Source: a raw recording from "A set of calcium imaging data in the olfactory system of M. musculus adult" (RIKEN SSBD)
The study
In vivo two-photon GCaMP imaging (Olympus FV1000) in adult mice, covering sensory neuron cell bodies, their axon terminals in glomeruli, and mitral/tufted cells. It compares activity during nasal airflow (natural breathing, artificial sniffing or continuous flow) and during odors at several dilutions.

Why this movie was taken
It is one of many recordings in that comparison, here of olfactory bulb mitral/tufted cells (dendrites in glomeruli, inferred). Amyl acetate 1:1000 and continuous airflow in place of sniff pulses are both inferred from file labels; the odor itself may be pulsed. GCaMP variant is not recorded. Both panels show the same 509 x 24 µm strip, 0.66 µm per displayed pixel. Top: fluorescence in gray, fixed contrast. Bottom: dF/F against the 41-46 s mean; black no change, red to yellow to white increases, blue to cyan decreases. 188 frames, 0.106 s apart, each the mean of 3 scans, so faster changes are blurred. The clip covers 41.0-60.8 s of 315 s. Stimulus times were not recorded; the first of six presentations is inferred at about 48 s. No motion or bleaching correction, so brightness can also change through movement.

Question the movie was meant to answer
Does mitral/tufted calcium signal change around the inferred odor presentation under continuous airflow, and if so where, when and in which direction?

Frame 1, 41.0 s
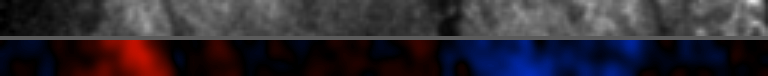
Mitral and tufted cells, the output neurons of the olfactory bulb, each send a primary dendrite into a glomerulus, where its tuft receives glutamate from sensory axons that share one receptor type. Periglomerular and short-axon cells shape that drive within and between glomeruli, so an odor can excite some tufts and suppress others. GCaMP reports the resulting calcium, a slow proxy for firing and synaptic input. Sensory neurons also respond to airflow itself, and sniffing normally delivers both air and odor in pulses. Continuous flow should remove much of that rhythm, so the experiment asks what amyl acetate evokes without it.

The strip probably crosses several glomeruli: patches of mottled neuropil are separated by dark gaps, likely vessels or glomerular borders, and the brightest end holds small ring-like profiles that could be cell bodies or dendrites. Odor is not expected for about 7 s, yet the tufts are not uniformly quiet. One compact patch near the dim end sits above its own 41–46 s mean, while a broad territory beyond the widest dark gap sits below its mean. This suggests ongoing, locally independent activity, driven perhaps by airflow or by intrinsic bursting, although tissue movement could contribute. Neither patch can yet be called odor-excited or odor-inhibited.

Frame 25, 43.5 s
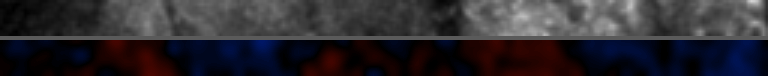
The tufts keep fluctuating on their own before the expected odor, and the broad territory beyond the widest gap is not steadily suppressed. It climbs 15–25% above its mean at about 41.3, 42.0 and 43.1 s and sinks about 20% below it near 42.5 s, so rises and dips alternate roughly every second. Its two halves mostly move together, but not exactly: the half beside the gap rises first at 41.2 s, leaving the half toward the bright end raised alone at 41.4 s, and now only the half beside the gap stays slightly raised. The territory may therefore contain two coupled glomeruli rather than one. The compact patch near the dim end lost its excess within about 0.3 s, regained much of it at 41.6 s and was below its mean by 42.2 s.

In other work, cells sharing a glomerulus synchronize through gap junctions, glutamate spillover and external tufted cell bursts, which could explain rises that stop near the dark borders. Dark landmarks stay in place, arguing against sideways movement, though shifts in depth remain possible. Any odor response must exceed or outlast these swings.

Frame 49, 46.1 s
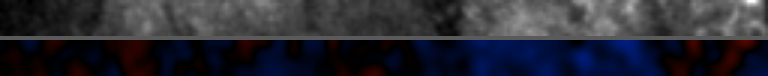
The tufts still show brief, mostly unsynchronized swings with no sustained change, as expected if no odor has arrived. The strongest is at the bright end, where the neuropil around the ring-like profiles rises about 20% together at 45.2 s and is back near or below its mean by 45.7 s. The territory on the dim side of the widest gap makes its own largest swing so far at 43.8 s, about 16% up and gone by 44.1 s. The broad territory beyond the gap alternates too, and at 46.1 s both halves are low. They also moved together at 44.4 and 44.8 s, although they split at 43.5 and 43.8 s.

The neuropil between the compact patch and the territory on the dim side of the gap is raised at 44.8 s, low at 45.2 s and raised again at 45.7 s, roughly opposite to the broad territory. Inhibition between glomeruli through short-axon cells could do this, but three reversals are too few to show it. Losses of this size within a few tenths of a second are possible for a fast GCaMP. Fine spots inside the dark gap keep their brightness while the tufts around them swing, which argues against tilts of the whole field in depth.

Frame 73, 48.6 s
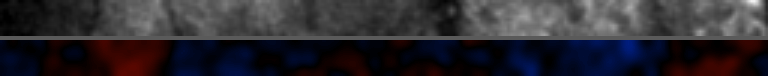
Around the inferred odor onset near 48 s, no mitral/tufted territory has left its baseline range. The tufts are still swinging, mostly within about 0.5 s, and no rise holds through 48.6 s. The odor may not have reached the epithelium yet, or these glomeruli may respond weakly to amyl acetate.

The halves of the broad territory now separate repeatedly. The half toward the bright end is 10–20% low from 46.1 to 46.7 s and low again at 47.4 and 48.2 s, while at 46.5, 47.4 and 48.2 s the half beside the gap is near or slightly above its mean. Yet both rise at 46.9–47.0 and 47.8 s, and both sink at 48.4–48.5 s. These splits fall near a small dark profile and restore the two-glomerulus reading I weakened earlier, probably with some shared drive.

The compact patch near the dim end rises nearly 30% at 47.5 s, is low at 48.2 s and raised again by 48.6 s. Its rises largely stop at a thin dark line, as expected for one glomerulus. Neighbouring territories do not swing with it, so a shift of the whole field in depth is an unlikely cause; local bursts fit better.

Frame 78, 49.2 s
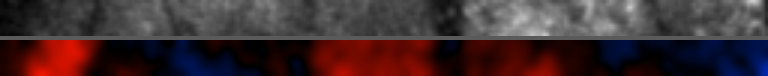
Three mitral/tufted territories switch on together, probably the first odor-driven excitation. Through 49.0 s they stay near or slightly below their means. By 49.2 s calcium is up in the dimmest neuropil outside the compact patch, in the territory on the dim side of the widest gap, and more weakly in the half of the broad territory beside that gap. The dimmest neuropil rises most, more than in its earlier swings, and also brightens in raw fluorescence, although its low baseline exaggerates dF/F.

The compact patch and the bright end do not join, and the rises stop near dark borders, as expected if only some glomeruli receive strong amyl acetate input. Near-simultaneous onset in separated territories suggests shared sensory drive about 1 s after inferred odor onset, perhaps the delivery and receptor delay. This makes my weak-response explanation at 48.6 s less likely. With only one raised frame, persistence must still rule out a burst or focal shift.

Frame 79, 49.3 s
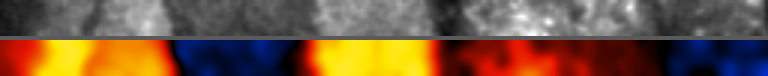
The mitral/tufted tufts of selected glomeruli are now strongly excited. Within about 0.1 s, calcium in the dimmest neuropil and in the territory on the dim side of the widest gap climbs far beyond any earlier swing, and both brighten clearly in raw fluorescence. This makes a burst of the baseline kind or a focal shift much less likely.

The compact patch, near its mean at 49.2 s, has now joined, so its absence then was a delay of about one frame, not a lack of response. Its receptor input may be weaker or slower to reach threshold. The half of the broad territory beside the gap rises moderately, the other half only slightly.

Between the compact patch and the strongly active territory, the neuropil stays slightly below its mean, with sharp edges on both sides. Excitation is therefore confined to particular glomeruli, as receptor-specific odor input predicts. That neuropil and the bright end are still within their baseline range, so inhibition is not shown.

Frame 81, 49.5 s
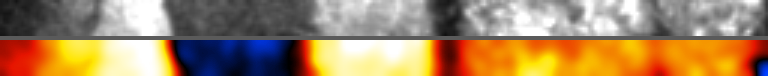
Excitation now reaches mitral/tufted tufts along most of the strip, in sequence. The compact patch, a frame late at first, jumps at 49.4 s to become one of the strongest responders, so its delay did not mean weak final drive as I suggested. The bright end, below its mean at 49.3 s, rises at 49.4 s and has about doubled by 49.5 s, correcting its apparent non-response. Both halves of the broad territory also climb to similar levels, nearly twice their means.

The early responders peak at 49.4 s: the dimmest neuropil and the territory on the dim side of the widest gap slip slightly by 49.5 s, about 0.2 s after switching on. Only the compact patch is bright enough for display saturation to hide its exact peak. In other work, receptor affinity and odor concentration set such latencies; lateral excitation could also recruit the later tufts.

The neuropil between the compact patch and the strongly active territory stays slightly below its mean. It is probably a glomerulus with little amyl acetate input or with its drive cancelled by inhibition, but a drop this small does not prove suppression.

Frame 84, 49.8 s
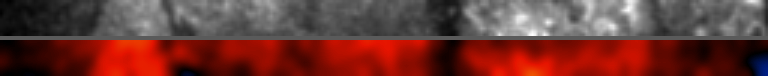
Excitation is fading in the glomeruli that fired first, while their quiet neighbour is recruited late. From 49.5 to 49.8 s, mitral/tufted calcium falls steeply in the compact patch, the dimmest neuropil and the territory on the dim side of the widest gap, and more gradually in the broad territory. The bright end, last to join, is already close to its mean. Such a shared decline suggests that sensory drive is dropping or inhibition, perhaps from periglomerular cells, is catching up. The losses respect fixed borders and are complete within a few tenths of a second, so the indicator can follow quick falls in these tufts.

The neuropil between the compact patch and the strongly active territory crosses from below to about 20% above its mean by 49.7 s, nears 30% by 49.8 s and gains mottled texture in raw fluorescence. Its largest earlier swing was about 12%, so this is a response of its own, about half a second behind the first responders. My reading of little or cancelled drive now looks incomplete: its input may be slower, or inhibition by its neighbours may be lifting as they fade.

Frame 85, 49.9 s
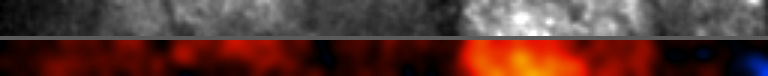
Odor excitation is now splitting by glomerulus: most mitral/tufted tufts keep losing calcium, but the half of the broad territory beside the widest gap rises again. Within about 0.1 s that half climbs from under 40% to about 70% above its mean and brightens in raw fluorescence, while the half toward the bright end falls. This is the clearest support yet for two glomeruli. Renewed firing beside the gap probably reflects later receptor drive or a fresh burst from its external tufted cells.

The compact patch drops to only slightly above its mean, and the territory on the dim side of the gap comes close to its own, while the dimmest neuropil stops falling. Their late-recruited neighbour stays modestly raised. Falling input or inhibition could end the early responses. The compact patch loses about two thirds of its excess in one frame, near the limit for quick GCaMP variants, but neighbours change in opposite directions across fixed borders, so a shift of the whole field in depth could at most exaggerate it.

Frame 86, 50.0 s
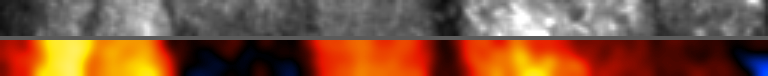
A second wave of excitation hits the mitral/tufted tufts that fired first, about 0.8 s after the first onset. Between 49.9 and 50.0 s, calcium climbs steeply in the compact patch, the adjoining dimmest neuropil and the territory on the dim side of the widest gap, and all three brighten in raw fluorescence. My suggestion of falling input or inhibition ending the early responses therefore described only a pause. The half of the broad territory beside the gap stays high, having risen one frame sooner, so the order of recruitment differs from the first wave.

The late-recruited neighbour drops to about its mean as the glomeruli on both sides of it reactivate. This repeats its opposition during the first wave and makes inhibition by its neighbours, probably through short-axon or periglomerular cells, more plausible, though it is not clearly below baseline. Breathing, patterned odor delivery or intrinsic bursting could pace the waves. A depth shift may exaggerate such abrupt changes.

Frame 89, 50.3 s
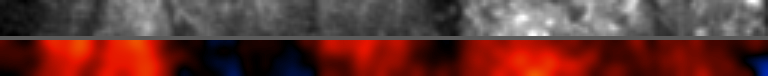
The second excitation wave peaks and fades within about 0.3 s, weaker than the first in most glomeruli and again with a different time course in each. Mitral/tufted calcium in the dimmest neuropil is near its peak at 50.0 s, while the compact patch and the territory on the dim side of the widest gap peak at 50.1 s. The half of the broad territory toward the bright end and the bright end itself join then, about one frame late as before. The territory on the dim side of the gap reaches only half its first peak and the bright end about a third, but the half beside the gap matches its first. Receptor adaptation, synaptic depression or recurrent inhibition could shrink a repeat this soon. By 50.2 s the early responders have lost over a third of their excess, while the broad territory declines more slowly. Peaks about 0.7 s apart suggest rhythmic drive, perhaps patterned odor delivery or network bursting, but two waves cannot settle the pacing.

The quiet neighbour sinks slightly below its mean across most of its width at 50.1–50.2 s, then recovers partly as its neighbours fade. Scattered light from them should raise its signal, so lateral inhibition is possible, though the dip remains within baseline swings.

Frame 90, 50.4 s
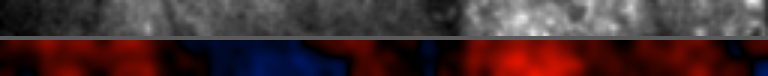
The second wave is collapsing in most mitral/tufted tufts, but the half of the broad territory beside the widest gap outlasts the rest. Within about 0.1 s, the compact patch and dimmest neuropil lose more than half of their excess calcium, and the territory on the dim side of the gap falls close to its mean. The half beside the gap stays about 30% raised, though its excited area shrinks. It also re-excited first at 49.9 s, so its tufts may receive longer-lasting receptor drive or burst more persistently.

The quiet neighbour now dips about 6% below its mean over most of its width as its neighbours fade. A drop of that size in one frame is ordinary scatter for this territory, so it neither supports nor excludes inhibition that outlasts the excitation driving it. In other work, strong lateral inhibition reached a given mitral or tufted cell from only about 5% of surrounding glomeruli (PMC6367436), so an inhibitory neighbour cannot be assumed.

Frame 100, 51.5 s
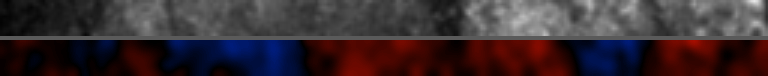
Excitation now divides at the widest gap. The dimmest neuropil and compact patch drop slightly below their means by 50.6 s and then hover near them, with no third wave. Beyond the gap the rhythm continues: the half of the broad territory beside it rebounds at 50.5–50.6 s and again near 51.1 s, and the bright end makes a third peak at about 50.8 s, slightly larger than its second. These glomeruli probably receive longer-lasting receptor drive or keep bursting.

The territory on the dim side of the gap pauses, slightly below its mean at 50.5–50.6 s, then fires again. Calcium rises from 50.9 s in its middle, reaches both borders over about half a second and is some 20% up by 51.5 s. This slow second phase looks unlike the two sharp waves, so tufts with later drive, perhaps of mitral cells, or a persistent network state may carry it.

The half toward the bright end sits 5–13% below its mean from 51.0 to 51.5 s between two active neighbours. Lateral or post-excitatory inhibition could do this, but before the odor it dipped further and stayed low for about a second, so inhibition is not shown. The quiet neighbour rises slightly at 50.6 s and dips at 51.5 s, both within its baseline range.

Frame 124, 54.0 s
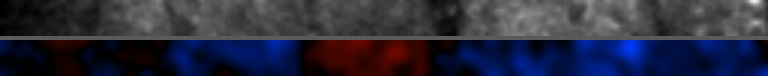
One glomerulus builds a lasting response while most of its neighbours return to or below baseline. The mitral/tufted tufts on the dim side of the widest gap, re-excited from 50.9 s after their pause, climb slowly to nearly 50% above their mean at 52.4 s and are still about 20% up at 54.0 s. Such a delayed ramp suggests slowly arriving receptor drive or persistent bursting rather than the tail of the sharp waves. The elevation stops at both borders, so a whole-field focal shift cannot explain it.

The half of the broad territory beside the gap loses its excess by about 52.0 s and is about 20% below its mean by 53.4 s. The bright end rises briefly at 52.2 and 53.5 s. The half toward the bright end dips at 52.3, 53.1 and 53.9 s, about 0.8 s apart, nearly regaining or passing its mean between. Its last two dips reach about 30% down, deeper than any before the odor, and the compact patch drops as far at 53.5 s. Lateral or post-excitatory inhibition, or rhythmic loss of spontaneous bursts, is plausible. Spots in the dark gap hold their brightness, which weighs against movement, while bleaching could add only a slow deficit.

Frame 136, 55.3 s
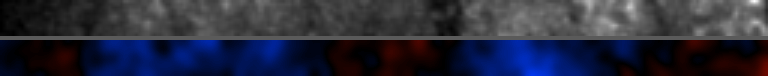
The prolonged response on the dim side of the widest gap continues but falters. Its mitral/tufted tufts stay about 20% above their mean for most of 54.0 to 55.1 s, about six seconds after onset, then are patchy and only slightly raised at 55.2–55.3 s. Two weak frames cannot separate dwindling receptor drive from a pause in ongoing bursting.

The half of the broad territory beside the gap, excited until about 52 s, has been below its mean since about 53 s, most deeply at 54.6–54.7 s, a quarter down. Its longest pre-odor stretch below the mean was only about 1.3 s, so this is a genuine held decrease. Excitation followed by a deficit fits after-inhibition by granule or periglomerular cells, or simply lower spontaneous firing. Uniform bleaching is a poor explanation, because the dimmest neuropil and the bright end show no such loss. The half toward the bright end also stays low but nears its mean at 55.3 s, so the deficits are not uniform.

Brief independent bursts return elsewhere: the compact patch rises only at 54.5 s and is otherwise low, and the bright end rises from 54.9 s, peaking at 55.1 s. Both resemble pre-odor activity and need no new stimulus.

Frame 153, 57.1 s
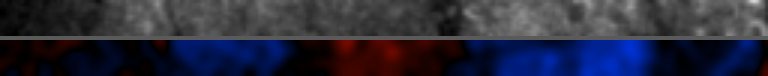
The mitral/tufted tufts on the dim side of the widest gap recover from their lull and stay excited. They are about 25% up at 55.6 s and remain mostly 12–20% up through 57.1 s, about eight seconds after onset. Continuing receptor drive or persistent network excitation could sustain them. The elevation still stops near both borders.

The neighbours on both sides mostly stay below their means, including the half of the broad territory beside the gap, low in every frame. That pattern fits lateral inhibition around an active glomerulus, but lower spontaneous firing would look the same, and bleaching could deepen the shallowest deficits.

The half toward the bright end passes its mean at 55.4 s, dips at 56.1–56.5 s, nearly recovers by 56.8–56.9 s and dips again at 57.1 s. Its bright processes fade and return with these dips, but they faded just as much in its dips before the odor, as calcium loss in those processes would cause. Spots in the gap and the ring-like profiles at the bright end hold steady, so a focal shift is less likely than rhythmic loss of activity or inhibition. The bright end's burst was over by 55.4 s; a smaller one follows at 56.1–56.2 s.

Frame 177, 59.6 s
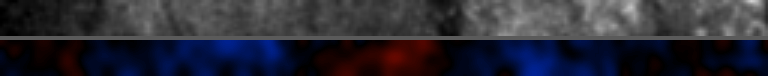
The mitral/tufted tufts on the dim side of the widest gap remain biased toward excitation about 10 s after onset, but more weakly. Their calcium is patchy at 57.5–58.1 s, slightly raised at 58.4 s, nearly at its mean at 58.8 s and about 15% up by 59.2–59.6 s. Weak receptor drive or recurring local bursts could do this. At 58.8 s nearly every other bright territory is also low, so a small focal shift may contribute.

The broad territory recovers abruptly. The half toward the bright end is almost 30% low at 57.2–57.3 s, touches its mean at 57.7 s and is some 20% low again at 58.3 and 59.0 s, while the half beside the gap stays low throughout. Then between 59.0 and 59.1 s both jump from about 20% below to just under their means, and they stay within about 10% of them through 59.6 s. Other territories do not jump with them. Bleaching cannot reverse, so the deficit was mostly something releasable: shared inhibition lifting, or a common burst restoring spontaneous firing. The half beside the gap keeps a local dip near the small dark profile.

The quiet neighbour stays low, even when the prolonged responder nearly falls silent, which weakens lateral inhibition from that glomerulus as its moment-to-moment cause. The bright end's rise at 58.4 s is gone by 58.8 s, like a baseline burst.

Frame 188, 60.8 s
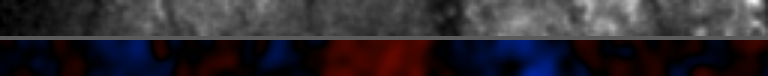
The prolonged responder is still active as the clip ends, about 11.5 s after onset. Mitral/tufted tufts on the dim side of the widest gap stay 10–20% raised, falter at 60.4 s and recover across the territory by 60.8 s. Weak continuing receptor drive or an odor-triggered shift in network activity could sustain them.

Their quiet neighbour reaches about its mean at 60.3 and 60.8 s while the responder is active, and falls at 60.4 s as the responder weakens. This argues further against moment-to-moment inhibition between them, and against bleaching as the whole deficit. The compact patch at 59.9–60.2 s and the bright end, peaking at 60.5 s, show only baseline-like bursts. The half beside the gap keeps its local dip, so slow suppression remains possible there.

Overall, the movie supports excitation from about 49.2 s: two brief waves across many glomeruli, a third peak only beyond the gap, and, after a pause, a prolonged response in one glomerulus. The broad territory then spent about six seconds below its mean, longer than any pre-odor dip, so calcium did decrease there. Whether inhibition caused it is unproven, and without recorded stimulus times or repeats, attributing any of this to odor remains an inference.

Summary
Mitral and tufted cells collect receptor-specific sensory input in glomerular tufts, while periglomerular and short-axon cells adjust that drive; GCaMP follows the resulting calcium slowly. From 41 to 49 s, individual territories rose and fell briefly without a sustained change, so the tufts were active before the inferred odor response. At 49.2 s several separated territories switched on. Excitation spread along most of the strip by 49.5 s, faded by 49.9 s and returned at 50.0–50.1 s in a second wave, weaker in most territories. The order of recruitment differed between waves, and one neighbouring territory stayed near or slightly below its mean through both peaks, responding only between them, at 49.7–49.9 s.

A third peak followed only beyond the widest gap, where activity lasted until about 52 s. The glomerulus on the gap's dim side paused at 50.4–50.8 s, fired again from its middle, peaked at 52.4 s and stayed raised, faltering at times, until the clip ended at 60.8 s. The broad territory meanwhile sank below its mean and recovered abruptly at 59.1 s. Shared odor drive probably started the response, and local circuits or unequal receptor input probably shaped its different durations.

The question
The movie answers this partly. Mitral/tufted calcium clearly rises from 49.2 s, about 1 s after the inferred onset. At 50.0 s the increase is strong in the compact patch and the adjoining dimmest neuropil, on the dim side of the widest gap and in the half of the broad territory beside it. The territory between the early responders stays near its mean. At 54.0 s only the dim side of the gap remains clearly raised, and it is still raised at 60.8 s.

Calcium also decreases. From about 53 to 59 s both halves of the broad territory average some 15% below their means, and the half beside the gap is low without a break, whereas no earlier dip lasted more than about 1.3 s. The decrease is real in the signal, but inhibition as its cause is unproven. One presentation without recorded timing, a control or motion correction cannot establish that odor caused either change.

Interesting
1. Two waves peaked about 0.7 s apart, and a third peak followed beyond the gap, although airflow is labelled continuous. In rats, continuous nasal airflow did not impose a breathing rhythm on the bulb (PMC3027679), so pulsed odor or network bursting is more likely than breathing. The waves are clear but their cause is not; record respiration and odor concentration, then repeat with constant odor and air alone.

2. One glomerulus fell silent after two waves, then stayed active for about 10 s while most neighbours returned to or below their means. Late or lingering receptor drive, or persistent external tufted cell bursting, could sustain it. I am fairly confident of the pause and local elevation, less so of the link to odor. Image sensory terminals and mitral/tufted tufts together across repeats, and vary odor duration.

3. The half of the broad territory toward the bright end dipped repeatedly from about 51 to 59 s, up to 30% and at times every 0.8 s, and both halves recovered within 0.1 s at 59.1 s. Lateral or post-excitatory inhibition is possible. Its fine processes faded with the dips, but equally in dips before the odor, while structures elsewhere held steady, so a focal shift is unlikely though not excluded. Co-image a calcium-independent red marker, then block GABA receptors locally.

